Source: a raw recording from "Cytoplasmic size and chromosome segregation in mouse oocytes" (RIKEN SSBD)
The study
The authors artificially halve or double the cytoplasm of mouse oocytes, film controls alongside, and ask whether cytoplasmic size affects the spindle, which has no centrosomes, and the chromosomes in meiosis I.

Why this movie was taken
It is one of many recordings made to compare oocytes of different cytoplasmic size. Whether this oocyte is halved, doubled or a control was not recorded, and it was not chosen for what it shows, so it may be uneventful. Left panel: confocal fluorescence, maximum projection of 11 planes 4 µm apart. The archive names no markers: green (EGFP) is probably spindle microtubules and magenta (mCherry) probably chromosomes, both inferred. Right panel: transmitted light, middle plane only. Field 53 µm, 0.119 µm per pixel. 161 frames, about 5.17 min apart, 0 to 826.9 min; the stage at the first frame is not recorded. Jumps of the whole field are probably the microscope re-centring. Images are smoothed, gamma 0.8, with fixed contrast per channel, so a weak channel can show mostly background; bleaching is uncorrected. 29 frames are missing and black.

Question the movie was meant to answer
How do the spindle and chromosomes behave over time in an oocyte of a given cytoplasmic size?

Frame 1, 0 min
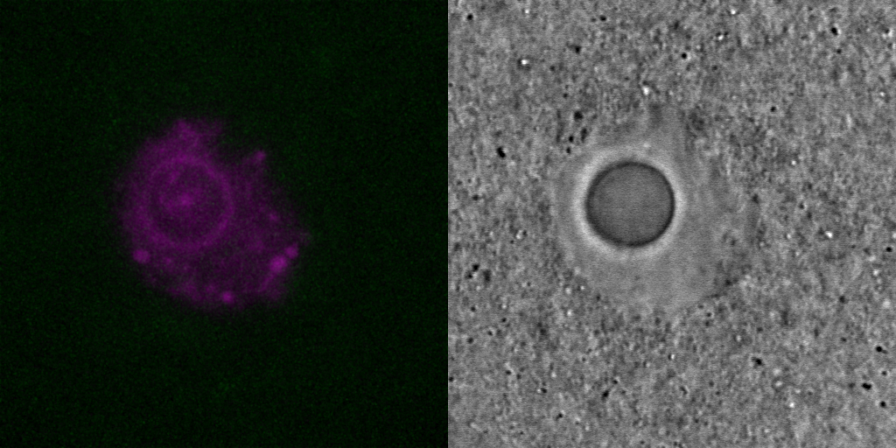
This mouse oocyte is still in prophase I, with its nucleus, the germinal vesicle, apparently intact. A smooth, organelle-free area about 24 µm wide interrupts the granular cytoplasm and holds one dense, round nucleolus about 11 µm across. The probable chromosome marker fills the same area, so its protein is still concentrated in the nucleus. It is brighter in a rim around the nucleolus, which suggests the "surrounded nucleolus" arrangement typical of fully grown, transcriptionally quiet oocytes, and in spots near the nuclear edge that are probably condensed chromatin. The nuclear outline is uneven. Whether the oocyte is still arrested, or already released and heading for breakdown, I can't tell from one frame.

The probable microtubule marker is barely above background, and no spindle is visible, as expected before nuclear breakdown.

In mouse oocytes generally, release from arrest activates CDK1, the envelope breaks down, and paired homologous chromosomes condense. Without centrosomes, many microtubule-organizing centres and chromosome-driven microtubule growth build a ball that becomes bipolar. The spindle then aligns the chromosomes, moves to the cortex and extrudes half of them in a small polar body.

The experiment asks how the cytoplasmic volume, with the nuclear factors it dilutes, affects that assembly and the fidelity of segregation. The field shows only part of the cell, but cytoplasm fills it to every corner, so the oocyte is wider than the field.

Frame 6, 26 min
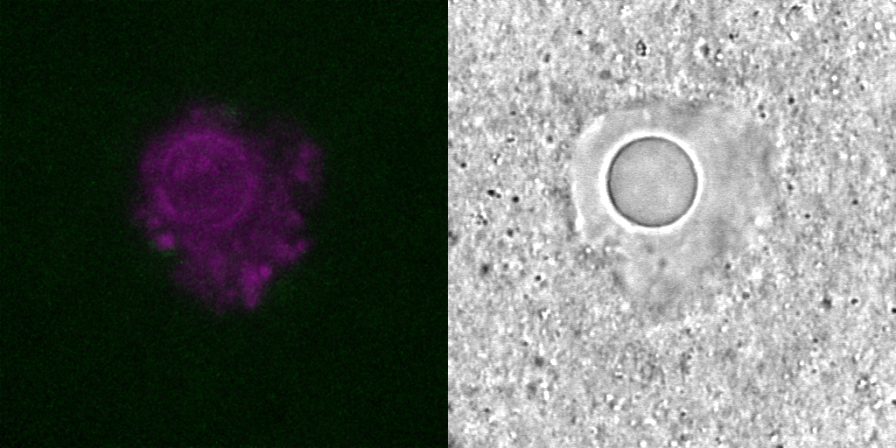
The oocyte keeps its germinal vesicle, but the nuclear envelope is being deformed continually. Its outline differs in every frame: broadly rounded at 5 min, pinched into a sharp corner beside the nucleolus at 21 min, and indented below the nucleolus at 26 min, where granular cytoplasm presses in. Bulges come and go rather than progress, so this looks like agitation of a soft envelope. In other mouse oocyte studies, cytoplasmic actin, myosin-driven vesicles and microtubules push on the nucleus this way; which acts here can't be seen.

The nucleolus stays round, about 11 µm across, and the probable chromosome marker remains confined to the nucleus, both arguing against breakdown so far. Peripheral chromatin spots change position without becoming more contrasted; they look brighter at 21–26 min only because the whole nucleus does, so there is no sign yet of progressive condensation. The probable microtubule marker shows no clear structure. An intact nucleus fits either continued arrest or a meiosis that has been released but has not yet reached breakdown.

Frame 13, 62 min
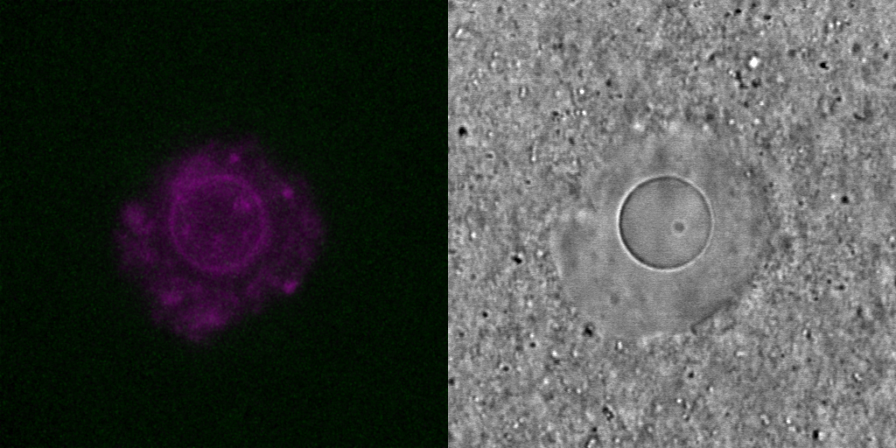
The oocyte has still not broken down its nucleus, and cytoplasmic forces probably keep working on the envelope. The outline is smoothly rounded at 41 min, wrinkled along one side at 52 min, bulging at 57 min and folded into a straight-edged corner at 62 min. The folds don't accumulate, and the granular cytoplasm stays outside. The nucleolus remains round, about 11 µm across, with chromatin rimming it. In mouse oocytes generally, the nucleolus disperses around envelope breakdown, so its persistence fits an intact nucleus.

A small inclusion about 1 µm wide, probably a nucleolar vacuole, appears within it at several times; focus changes may explain why it comes and goes.

The peripheral chromatin spots shift but don't merge or become steadily more compact, so condensation is still not progressing measurably. The probable chromosome marker hasn't spread into the cytoplasm, and the probable microtubule marker still shows no asters. Whether meiosis has been released remains unclear.

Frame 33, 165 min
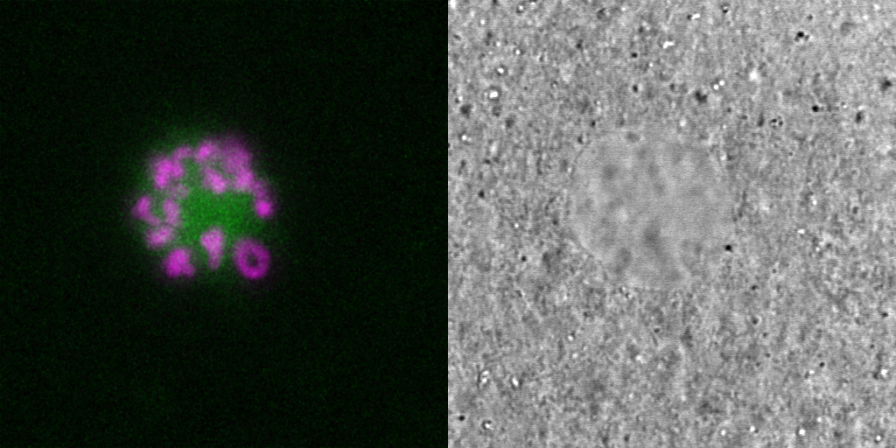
The oocyte has resumed meiosis: its nucleus breaks down at about 119–129 min, and a spindle begins to form. Condensation comes first. At 119–124 min the chromatin gathers into strands and clumps, leaving dark gaps as the nucleoplasmic haze thins, while the nucleolus is still intact against the nuclear edge. By 129 min the nucleolus has vanished, the haze has gone, and chromatin is densest near the nucleolus's former site. CDK1 activity is probably high, dissolving envelope and nucleolus while compacting the chromosomes.

Chromatin then gathers from about 24 µm across to about 18 µm by 140 min and 17 µm by 150 min. The probable microtubule marker rises faintly at 140 min and is clear in the chromatin's central gap by 145 min, roughly 20 min after breakdown. Most of the gathering therefore happens before any microtubules show clearly; microtubules too sparse to see, or contraction of surrounding actin, could help draw the chromosomes in.

At 165 min, compact bodies, probably bivalents, surround a brighter microtubule mass. One forms a ring, as homologues joined by crossovers near both ends can. No poles are evident. This matches the apolar ball described in other mouse oocytes (PMC12457643), where chromosomes move to the surface before bipolarity. The surrounding clear zone still excludes organelles, although the nucleus is gone.

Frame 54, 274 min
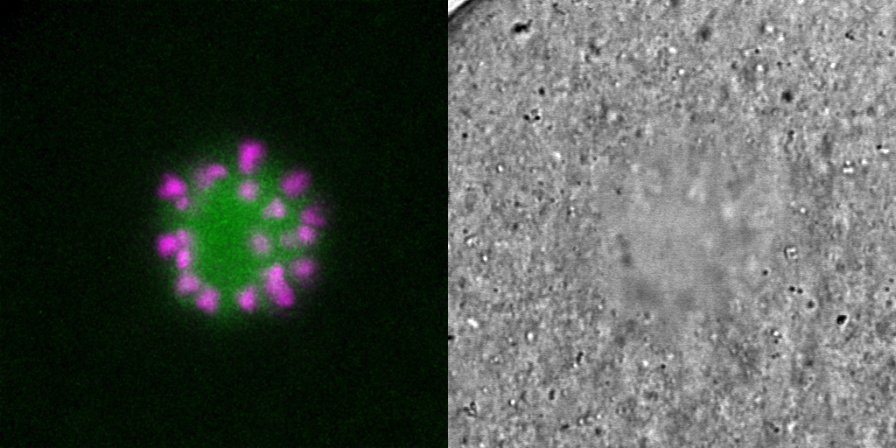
The oocyte enlarges its microtubule mass and carries its chromosomes outward on the surface, but no bipolar spindle is recognisable about 2.5 h after nuclear breakdown. The chromosomes spread from 16 µm across to about 19 µm by 186 min, then only to about 20 µm, while the central microtubule signal broadens and brightens. Chromatin that was crowded resolves into almost 20 bodies, close to the 20 bivalents expected in mouse. Growing microtubules and chromosome-bound motors probably push them outward.

By 274 min most bivalents ring a nearly chromosome-free centre. In other mouse oocytes, chromosomes form an equatorial belt before bipolarity; this could be one seen end-on, or a spherical shell flattened by projection. The ring bivalent looks like a 4 µm rod from 217 min, matching its earlier diameter, so it probably turned edge-on.

The clear zone loses its sharp border by 186–202 min, probably as membranes disperse. The visible cell surface remains over 30 µm away, with no sign of migration toward it.

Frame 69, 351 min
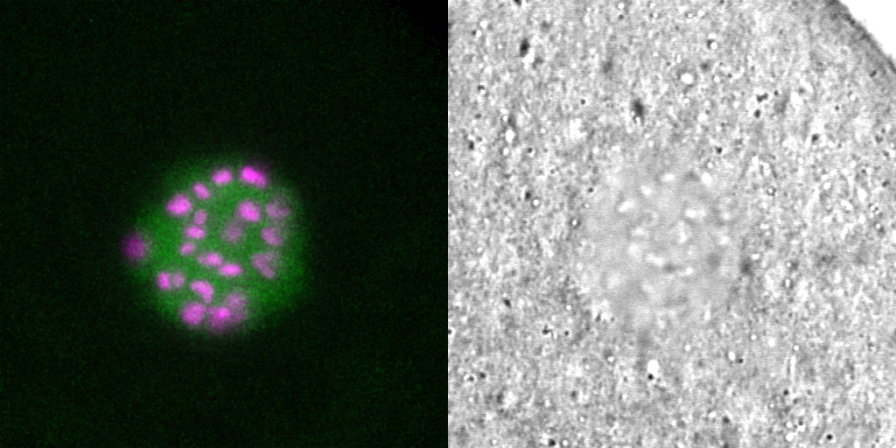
The oocyte's microtubules are outgrowing its chromosomes, but the mass stays round and no two poles can be told apart almost 4 h after nuclear breakdown. It widens slightly, from about 19.5 µm at 274 min to about 21 µm at 351 min, while the chromosome shell shrinks from about 21 to 19 µm. Microtubule signal therefore now extends past most chromosomes on two opposite sides. The ring of bivalents around an open centre persists to 310 min, with individual bodies shifting; from 315 min bivalents lie across the middle too, and the microtubule mass has lost its central peak.

In other mouse oocytes, the motor kinesin-5 then slides antiparallel microtubules apart and stretches the ball into a bipolar spindle (PMC12457643); no such stretch is visible yet. Rotation of the whole mass could fill the ring's centre in projection, so a belt seen end-on remains unproven.

One hazy chromosomal body lies at the outer edge of the microtubules, its centre about 5 µm from its nearest neighbour's. It may be a poorly attached bivalent; its blur suggests it is out of focus. The mass remains deep in the cytoplasm, its near edge over 20 µm from the visible surface, without clear migration.

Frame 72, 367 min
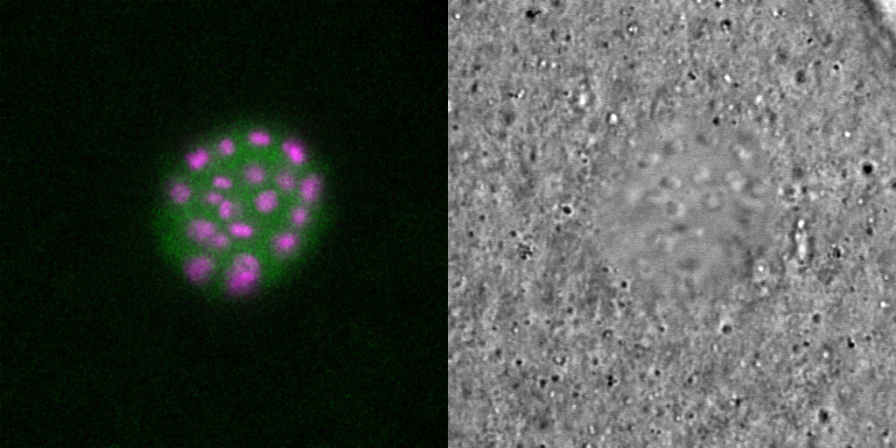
The oocyte is still remodelling a rounded spindle, which stretches briefly and relaxes without becoming bipolar. The microtubule mass is oval at 357 min, about 23 by 19 µm, but nearly round again at 367 min, about 21 by 19 µm, with no focused poles. A brief stretch followed by relaxation, or a tilting mass seen in projection, would look the same.

The bivalents keep changing places, and about 19–20 bodies now spread across the whole mass rather than forming a ring or plate. This weakens the end-on belt idea and favours a shell flattened by projection. The hazy outlying body, if I've followed it correctly, moves inward: its centre goes from about 7 to 4.5 µm from one of its neighbours' by 367 min, and it now lies within the microtubule signal. Microtubule capture or chromosome-bound motors could draw it in, though rotation could also bring it inward in this view.

The visible surface shifts with the mass, so there is still no clear migration.

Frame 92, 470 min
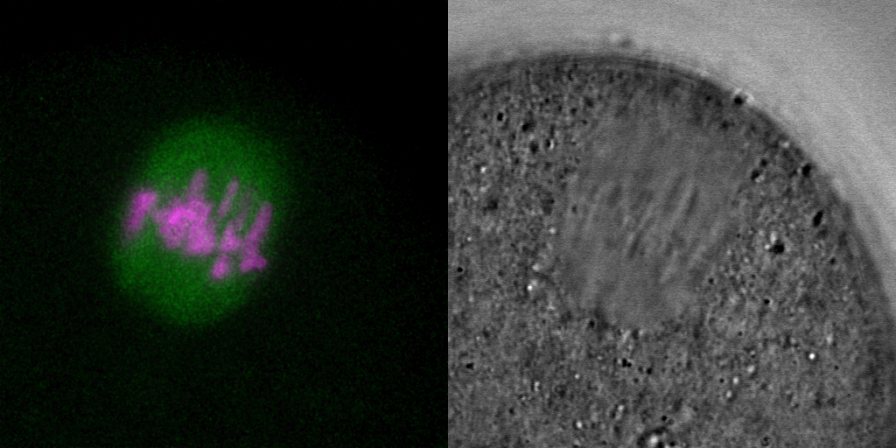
The oocyte has made its spindle bipolar and is now aligning its bivalents, nearly 6 h after nuclear breakdown. The microtubule mass is a blunt oval of about 21 by 18 µm at 403 min, then swings its long axis and elongates to a barrel about 25 µm long by 455–470 min with broad, weakly focused ends. At 419 min some bivalents begin to look like short rods, and by 434 min many lie parallel to the new axis, probably because homologous kinetochores are being pulled toward opposite ends. They then gather into an uneven equatorial band. One bivalent still lies near the cortex-facing end at 455 min, but none does by 470 min, so it has probably congressed.

The spindle centre also goes from about 33 to 20 µm from the nearest visible surface. Most of that change comes early, to about 23 µm by 403 min, before any poles are clear; between 434 and 470 min the distance barely changes, although one end now points at the cortex. Spindle migration is actin-driven in other mouse oocytes, but so early a step could equally be cell rotation or a change of plane. Cytoplasm filled the whole field in early frames, so the cell is at least about 70–75 µm across, which argues against a halved oocyte.

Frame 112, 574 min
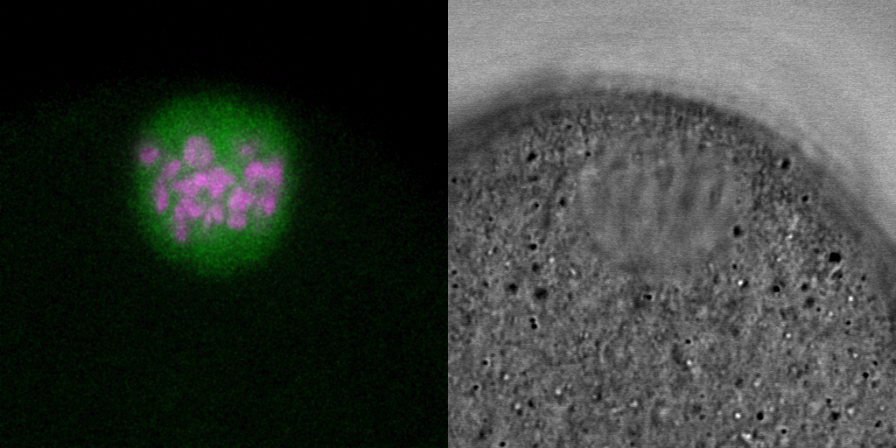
The oocyte holds its bipolar spindle in metaphase-like alignment while bringing it closer to the cortex. Its centre goes from about 20 µm from the nearest visible surface at 470 min to about 15 µm by 491–506 min, stays near there, then reaches about 12 µm by 563–574 min. This supports migration, probably actin-driven, which would place the division for a small polar body, though a change in the plane or cell rotation could still contribute.

The bivalents' band alternates between tight and loose. It is tight at 481–496 min, with most chromatin within 7–8 µm along the spindle, broad at 506–522 min (10–11 µm), tight again at 527–537 min (about 8 µm), and broad from 548 min on. The spindle tends to look shorter, 22–23 µm rather than 24–26 µm, when the band looks broad. That is what tilting toward the viewer would produce, and a tilt of about 45° would be enough, so the loosening is probably at least partly projection rather than lost alignment. By the end the axis points toward the nearest cortex.

One rounded body, possibly the same bivalent, stays at the band's edge from 506 min. The bivalents have not split into two sets, so anaphase hasn't begun about 7.5 h after nuclear breakdown.

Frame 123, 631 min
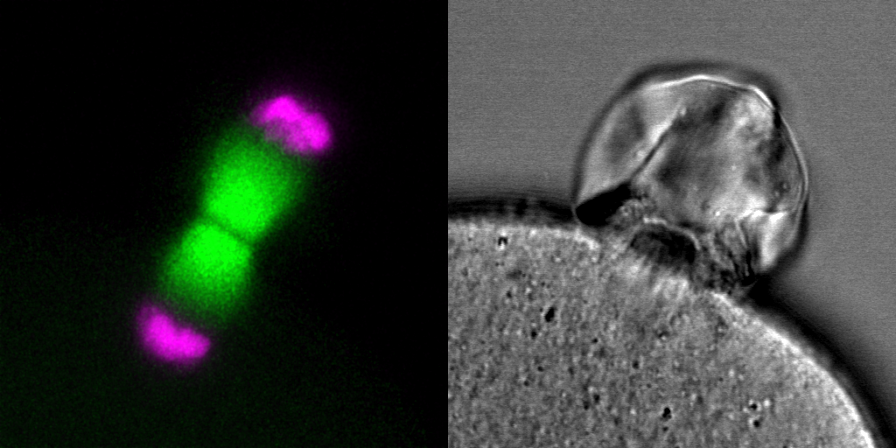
The oocyte enters anaphase I about 8 h after nuclear breakdown and is extruding its polar body. At 594 min the bivalents are still paired; by 600 min they give way to smaller, more numerous bodies, probably homologues just coming apart as APC/C activates separase, which cleaves arm cohesin. By 605 min two sets are already about 14 µm apart, and the spindle's outer end has been driven into a new cortical bulge. In other mouse oocytes, CDK1 inactivation triggers this last push through formin-built actin, after anaphase starts (PMC6168559). The sets reach about 24 µm apart at 615 min, 25–26 µm at 620 min and 29 µm at 631 min, so separation is fast, then slows.

At 605 min a dim body, about 2–3 µm across, lies between the sets, nearer the outer one. It may be a lagging chromosome or trailing arm, out of focus. By 615 min nothing is left between the compact sets, so it was probably delivered; which set took it can't be seen.

The bulge widens from about 17 to 27 µm. The central spindle brightens and its waist narrows from about 12 to 7 µm, probably as an actomyosin ring squeezes bundled microtubules. The dark line across it from 625 min marks the midzone, where dense overlap proteins probably exclude the marker. Cytokinesis isn't visibly complete.

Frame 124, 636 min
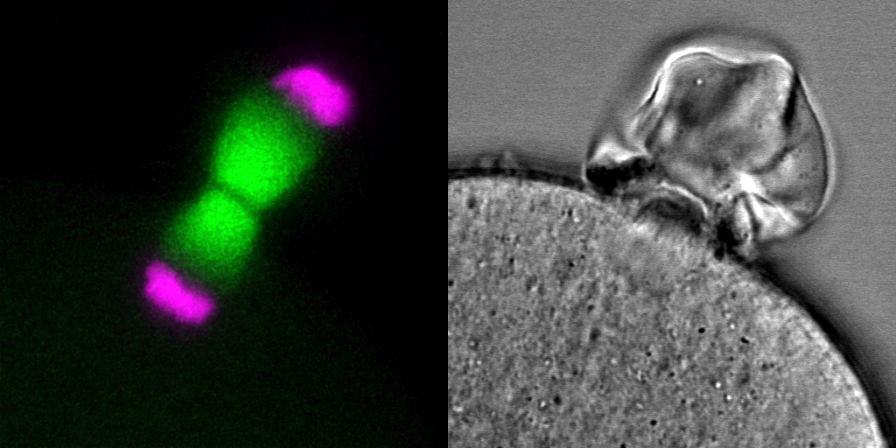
The oocyte has almost finished moving its chromosome sets apart and is now mainly reshaping the emerging polar body. The sets stay about 29 µm apart, as at 631 min, so spindle elongation (anaphase B) has slowed or stopped. Both look like compact bars, the outer one a little denser, and no chromosome lags between them. Their shared displacement mostly follows a shift of the whole cell, and the spindle axis tips by only about 5°.

Microtubules remain concentrated on either side of the midzone and sparse beside the chromosomes. The waist is still about 7 µm wide, so any further ring constriction over these 5 min is too small to measure, and cytokinesis remains incomplete.

The bulge goes from a smooth dome to an angular, creased shape with a flattened top. Its cortex is probably contracting unevenly through actomyosin activity, which is often vigorous during cytokinesis, although slight rotation through the single transmitted-light plane could contribute.

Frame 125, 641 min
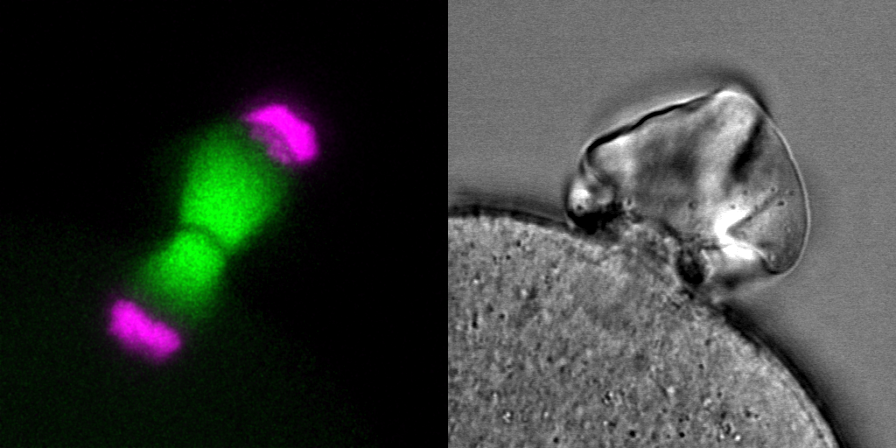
The oocyte has stopped lengthening its spindle, and its cleavage furrow is closing too slowly to judge over one 5-min step. The chromosome sets stay about 29 µm apart at the same spindle angle, now for a third frame, which strengthens the view that rapid anaphase B is over. Their shared displacement follows the whole cell. The waist is 6–7 µm wide, at most a little narrower than before, with the dark midzone line across it, so the bundled central spindle still links oocyte and polar body.

The outer set now looks like a curved band, with a dimmer patch on its spindle-facing side. This could be chromosome arms trailing behind their kinetochores, or a curved plate tilting in projection; it is continuous with the set, so it isn't a clear laggard. The inner set remains a compact bar.

The polar body keeps changing shape, its flattened top giving way to a lopsided wedge with a straight side, while staying about 28 µm wide. Its cortex is probably still contracting unevenly, though rotation could contribute.

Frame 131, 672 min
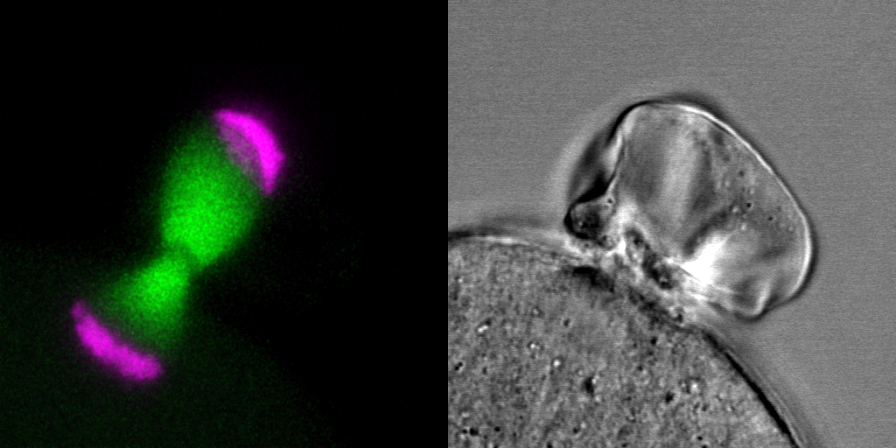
The oocyte keeps closing its cleavage furrow slowly while its two separated chromosome sets spread into broader, thinner plates. The central spindle's waist narrows from about 6.5 to about 4 µm over 31 min, roughly the pace since 631 min and much slower than the collapse during early anaphase. An actomyosin ring probably squeezes the bundled microtubules; the oocyte-side bundle becomes a cone flaring toward its chromosomes. The dark midzone line shortens but persists, and microtubules still link the two cells, so cytokinesis is incomplete.

The sets remain about 28–29 µm apart, so anaphase B has not resumed. The inner set widens from about 10 to 13 µm; the outer becomes a thin crescent about 11–12 µm long. Chromosomes may be fanning out over the broad spindle ends, though rotation of uneven plates could contribute. The outer set's dimmer patch persists on its spindle-facing side without separating, favouring a tilted, cupped plate over a laggard.

The polar body reshapes reversibly, lobed at 656 min, pointed at 662 min and smooth by 667 min, supporting fluctuating cortical contractions more than steady growth.

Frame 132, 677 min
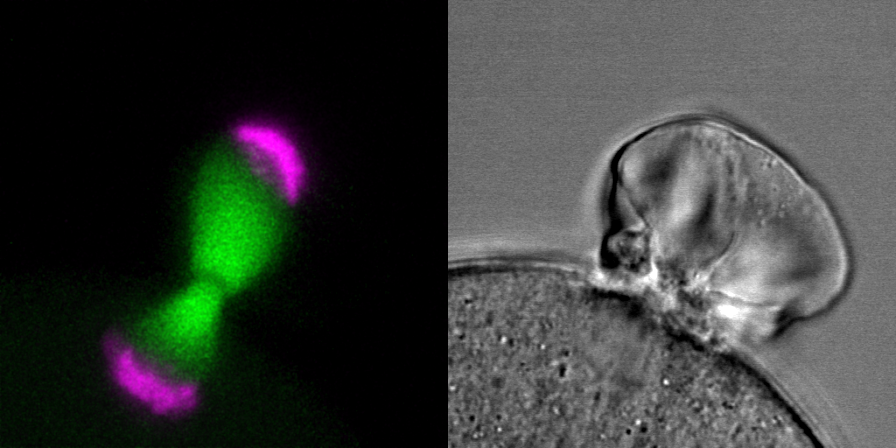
The oocyte holds its furrow nearly still over these 5 min while its inner chromosome set bends to match the outer one. The set in the oocyte goes from a nearly straight bar to a shallow cup opening toward the spindle, still about 13 µm across, with one end dimmer. Chromosomes may be wrapping around the broad spindle end, with their arms at the rim trailing, although a small tilt of an uneven plate would look similar. The outer set keeps its crescent and dimmer inner patch, and no chromosome lags between them.

The sets now lie slightly farther apart, about 30–31 µm against 28–29 µm before, and the spindle axis swings by roughly 5°, beyond the shift of the whole cell. The polar body has probably pivoted slightly on its neck, bringing the axis more into the viewing plane; a little renewed elongation would look the same. The waist remains about 4–5 µm wide, still crossed by the dark midzone, so microtubules continue to link the two cells and cytokinesis is unfinished. The polar body rounds into a smoother dome without widening, consistent with reversible cortical contraction, or with rotation.

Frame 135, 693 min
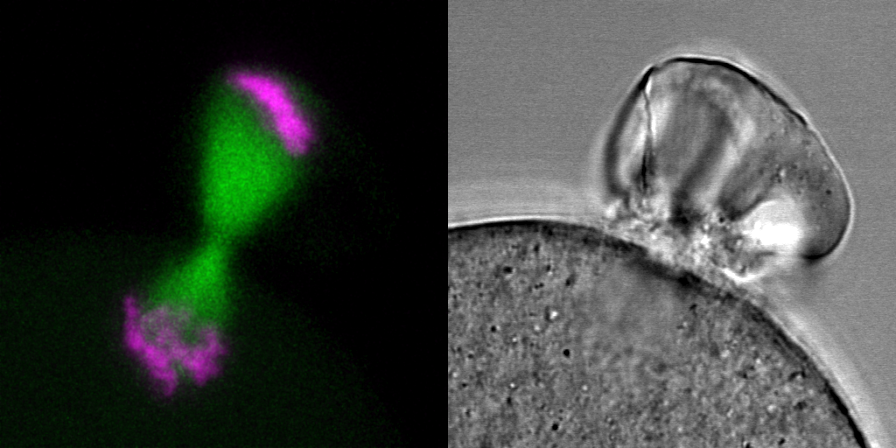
The oocyte now treats its two chromosome sets differently: the set it keeps loosens, while the polar body's stays packed. The inner cup, about 4 µm thick at 677 min, shows gaps and dim material on its spindle-facing side by 682 min. By 693 min it is a ragged horseshoe about 12 µm deep, with separate bodies at its edge. Chromosomes are probably losing their shared anaphase packing, perhaps as a step toward a second meiotic spindle; mouse oocytes normally enter meiosis II without an intervening interphase (PMC4418673). Tilting toward a face-on view could also spread them, but the outer set doesn't open in step; it thins to a bar and loses its dim patch, making lagging chromosomes there still less likely.

The waist narrows to about 3.5 µm and the dark midzone line nearly fades, so the furrow is closing again, though microtubules still link the cells. The oocyte-side cone dims, suggesting local microtubule loss. The sets stay about 31 µm apart.

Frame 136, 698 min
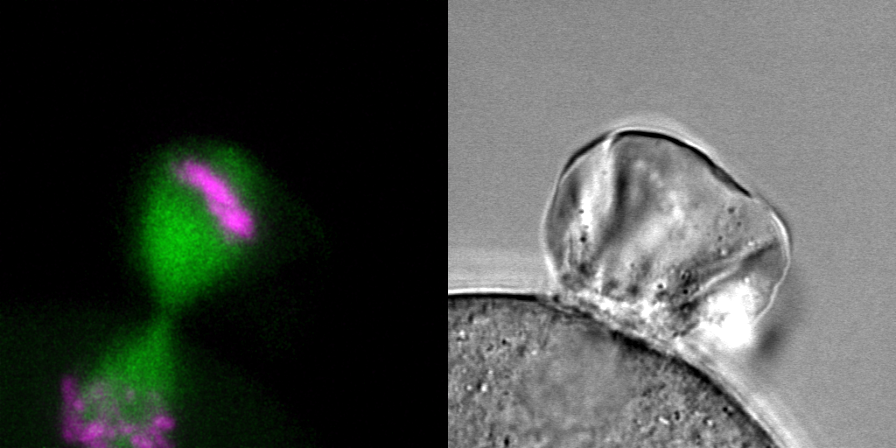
The polar body's chromosome set has let go of its place just under the cortex and now sits inside the microtubule mass. Its upper end was within about 2 µm of the surface at 693 min and is now about 4 µm below it. Relative to the neck it has moved roughly 1–2 µm back, beyond the shift of the whole cell. Microtubule signal now extends several micrometres past the plate on its cortical side, where it was faint before. Microtubules are probably regrowing around the chromosomes as anaphase organisation relaxes, though the body's pivoting or reshaping could contribute. The set remains a compact bar.

The neck narrows further, from about 3 to 2 µm, and dims, so the furrow is probably still closing, but a thin link persists. The oocyte-side microtubules stay a dim fan, with the inner set ragged; the field edge now cuts it off, so further loosening can't be judged. The polar body folds on one side without changing width.

